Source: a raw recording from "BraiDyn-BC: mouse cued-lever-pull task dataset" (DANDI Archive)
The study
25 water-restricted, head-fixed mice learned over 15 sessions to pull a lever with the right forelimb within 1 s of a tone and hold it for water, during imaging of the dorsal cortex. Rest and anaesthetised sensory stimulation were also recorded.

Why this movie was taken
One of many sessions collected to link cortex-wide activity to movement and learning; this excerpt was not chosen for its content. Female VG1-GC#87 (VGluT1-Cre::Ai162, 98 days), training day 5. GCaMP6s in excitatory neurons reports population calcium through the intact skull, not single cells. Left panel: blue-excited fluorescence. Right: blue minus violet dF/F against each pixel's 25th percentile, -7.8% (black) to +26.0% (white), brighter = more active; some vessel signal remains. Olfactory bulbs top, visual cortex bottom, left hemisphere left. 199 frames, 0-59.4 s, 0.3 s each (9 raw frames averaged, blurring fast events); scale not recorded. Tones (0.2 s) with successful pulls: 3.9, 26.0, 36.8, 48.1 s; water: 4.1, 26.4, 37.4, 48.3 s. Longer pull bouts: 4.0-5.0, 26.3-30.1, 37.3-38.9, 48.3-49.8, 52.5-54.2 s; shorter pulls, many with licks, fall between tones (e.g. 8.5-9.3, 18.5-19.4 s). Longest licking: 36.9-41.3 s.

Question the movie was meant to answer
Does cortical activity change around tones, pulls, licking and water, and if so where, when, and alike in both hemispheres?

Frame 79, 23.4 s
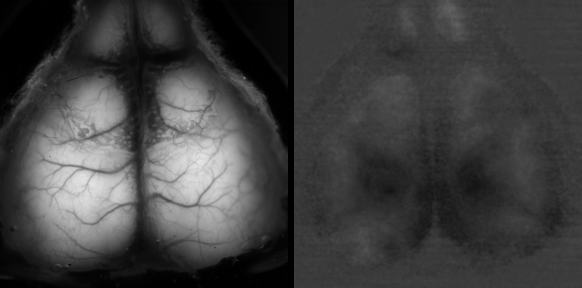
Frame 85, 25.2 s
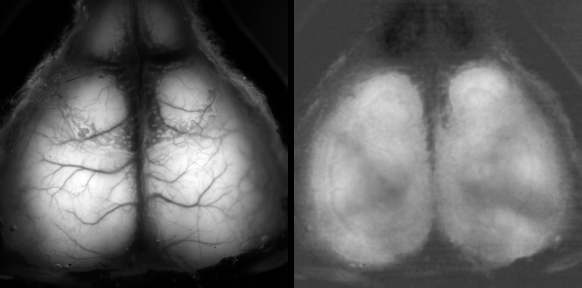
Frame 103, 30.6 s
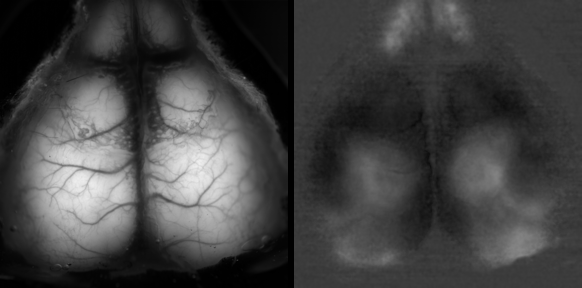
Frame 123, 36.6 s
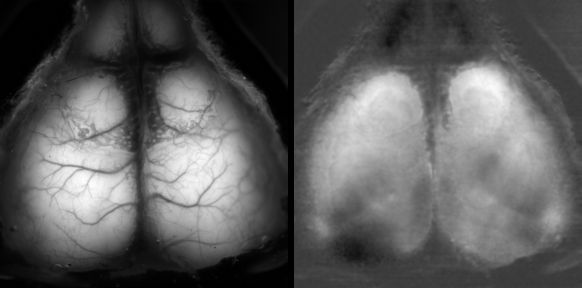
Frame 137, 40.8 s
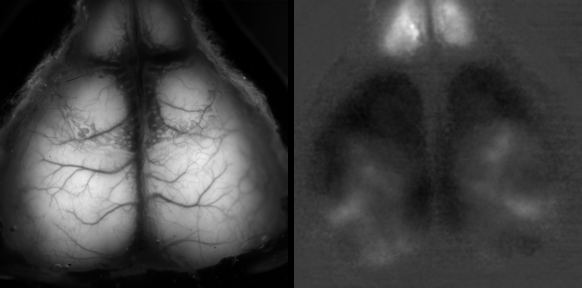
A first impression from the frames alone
The central somatosensory patch becomes a ring with a quiet core, nearly mirror-symmetric in both hemispheres. Frames: at 32.1 and 33.9 s each central patch holds a small round core with low calcium and a brighter crescent on its lateral side, in nearly matching places left and right. At 30.3 s the right patch is already stronger toward its lateral rim than at its centre. At 28.8 s the same region was filled and most intense at its centre on the right. My notes recorded only lateral foci. Inference: the core may be fatigued or inhibited after the long pull while neighbouring body-map territory stays active, or the core and rim may be different body parts. Two appearances on both sides, away from the midline veins, argue against noise. One excerpt cannot show whether prior strong activation is required.

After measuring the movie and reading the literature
Paired active spots beside quiet touch-cortex cores
For about five seconds after this mouse's longest lever pull, a small bright spot sat beside a slightly quieter core at nearly mirror-image places in the body-touch area of both brain halves; this followed 1 of the 15 pulls examined in this mouse, and weaker, briefer versions appeared without a long pull.

What could not be tested comes first: there is no limb or trunk map in this dataset, violet was not available alone, and only about 1 minute of a 30-minute session was seen. The body parts and the cause are therefore inferred.

The first reader saw a real pattern, once. After the mouse released the lever at 30.1 s, the central somatosensory patch of each hemisphere showed a small dim core with a bright spot on its lateral side, at nearly mirrored positions. The core stayed below its surroundings by more than 1% on both sides in 18 of 199 frames, all in one block at 31.5-36.9 s. The shape persisted while overall activity rose and fell by more than 10%. Blue fluorescence alone keeps the signs with six references, although the left core is weak. It does not follow vessels, and motion is negligible. Averaging and smoothing would not create mirrored spots.

"Ring" overstates it. The lateral spot is about 7% above the core at 33.6 s; the medial rim only about 1%. Nor is the place special to this moment: weaker closed rings pass a lenient test on both sides at 12.6-12.9 and 57.3 s, and on one side in 35 other frames.

Is the core fatigued? In favour, this was the longest pull, with almost twice the summed core signal of any other tested in this mouse, and the core's lead shrank during the pull. Against, the pattern followed 1 of 15 pulls in this mouse, the dip deepened for 3.5 s after release, and weak versions arose without a long pull. In another mouse 0 of 6 long pulls met the criterion, but 3 of 6 were slightly negative on both sides, and that test misses even this mouse's own event, so it counts for little.

The simplest reading is that core and spot are different body-map territories with different ties to behaviour. Core minus surroundings rose with body movement, clearly on the left and marginally on the right; the spot's link to stillness is weak. On the right the spot also lit at 17.1 and 45.9 s without a closed core; on the left, spot and weak core came together, which leaves local inhibition possible.

Two further movies of this mouse, 0 of 2, lack the pattern. Mirrored quiet spots elsewhere in the map occur in 5 of 5 movies. Bilateral ongoing activity, strong in S1, is the nearest published result I opened (PMC6510533); only this shape and timing are left as new. The deciding test is the full sessions: core depth against pull duration, with posture from the body camera.

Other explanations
1. Fatigue or after-suppression of the core (about 0.22). For: the event follows the longest pull (3.8 s), whose summed core signal was 80 and 92 %.s against at most 47 for the 14 other pulls tested in this mouse; core minus annulus falls from about 3.1 to 0.9 during the pull; the core is low against prediction. Against: 1 of 15 pulls in this mouse (1 of 7 here, 0 of 8 in two other sessions) is followed by a mean below -1 on both sides, although some windows contain later pulls; the dip is deepest 3.5 s after release; weak bilateral versions occur without a long pull (frames 43-44, 192). Mouse 53: 0 of 6 pulls of 3-4 s give below -1 on both sides at its pull-evoked peaks, but 3 of 6 are slightly negative on both sides (lowest -0.3/-1.1); mouse 119: 0 of 3. That test is weak: applied to this mouse's own event it gives -1.4 and -0.6 and so misses its own criterion. A threshold effect remains possible.
2. Active lateral inhibition from focus to core (about 0.15). For: on the left, focus and weak dip coincide at three times. Against: on the right, the focus at 17.1 and 45.9 s has no closed dip.
3. Vessel, motion, violet-subtraction or reference artefact (about 0.05). Averaging 9 raw frames blurs time but cannot place mirrored spots; 1 px smoothing is far smaller than the core; excerpting limits the count and sets the 25th-percentile reference. The ring map does correlate with the 25th-to-50th percentile map (0.67 right, 0.32 left), but blue alone with other references keeps the signs. Depth-summed signal through skull cannot localise layers.

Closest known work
Nearest: PMC6510533 (opened passages): ongoing calcium and voltage activity in awake mice is largely bilateral, notably in S1, with little overt movement. Same: mirrored S1 patterns. Differs: no sub-area ring, no lever pull. Left as new: only the particular spot-and-core shape and its timing after one long pull.
PMC5328594 (opened passages): wide-field GCaMP motifs, bilateral, with separate forelimb, hindlimb, trunk and unassigned S1 areas; one barrel-cortex neuron's map shows activation then a 2 s depression. Differs: spike-triggered averages, no ring.
PMC10097678 (opened passages): wide-field imaging and silencing locate forelimb proprioception in forelimb S1 and CFA. Differs: forelimb only; no after-effect in the passages read.
PMC7026117 (listing only): spontaneous limb and barrel motifs in voltage imaging. PMC3389675 (listing only): review of surround suppression.

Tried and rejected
Any quiet spot with eight brighter sectors: too permissive, 80 frames here and 94 at rest pass on both sides at scattered positions. Requiring mirrored fixed positions still gave a 16-frame run at 20.7-25.2 s, before the long pull; images show a broad dark patch there rather than a ring with a lateral spot.
Regression on four surrounding sectors: core about -2.0, focus +1.9 and +2.6 in frames 103-118; residual SD of 1.4-1.6 and serial correlation prevent a p value from one event.
Mirror symmetry does not single out these frames (0.48 against a median of 0.55).
Strongest pull-evoked peak as core: landed at other, more anterior-lateral sites in this mouse, so it does not test the identical core elsewhere.
My first draft said the spot appeared at 17.1 and 51.3 s without a quiet core; a check shows a weak left core then, and the claim is now limited to the right side.

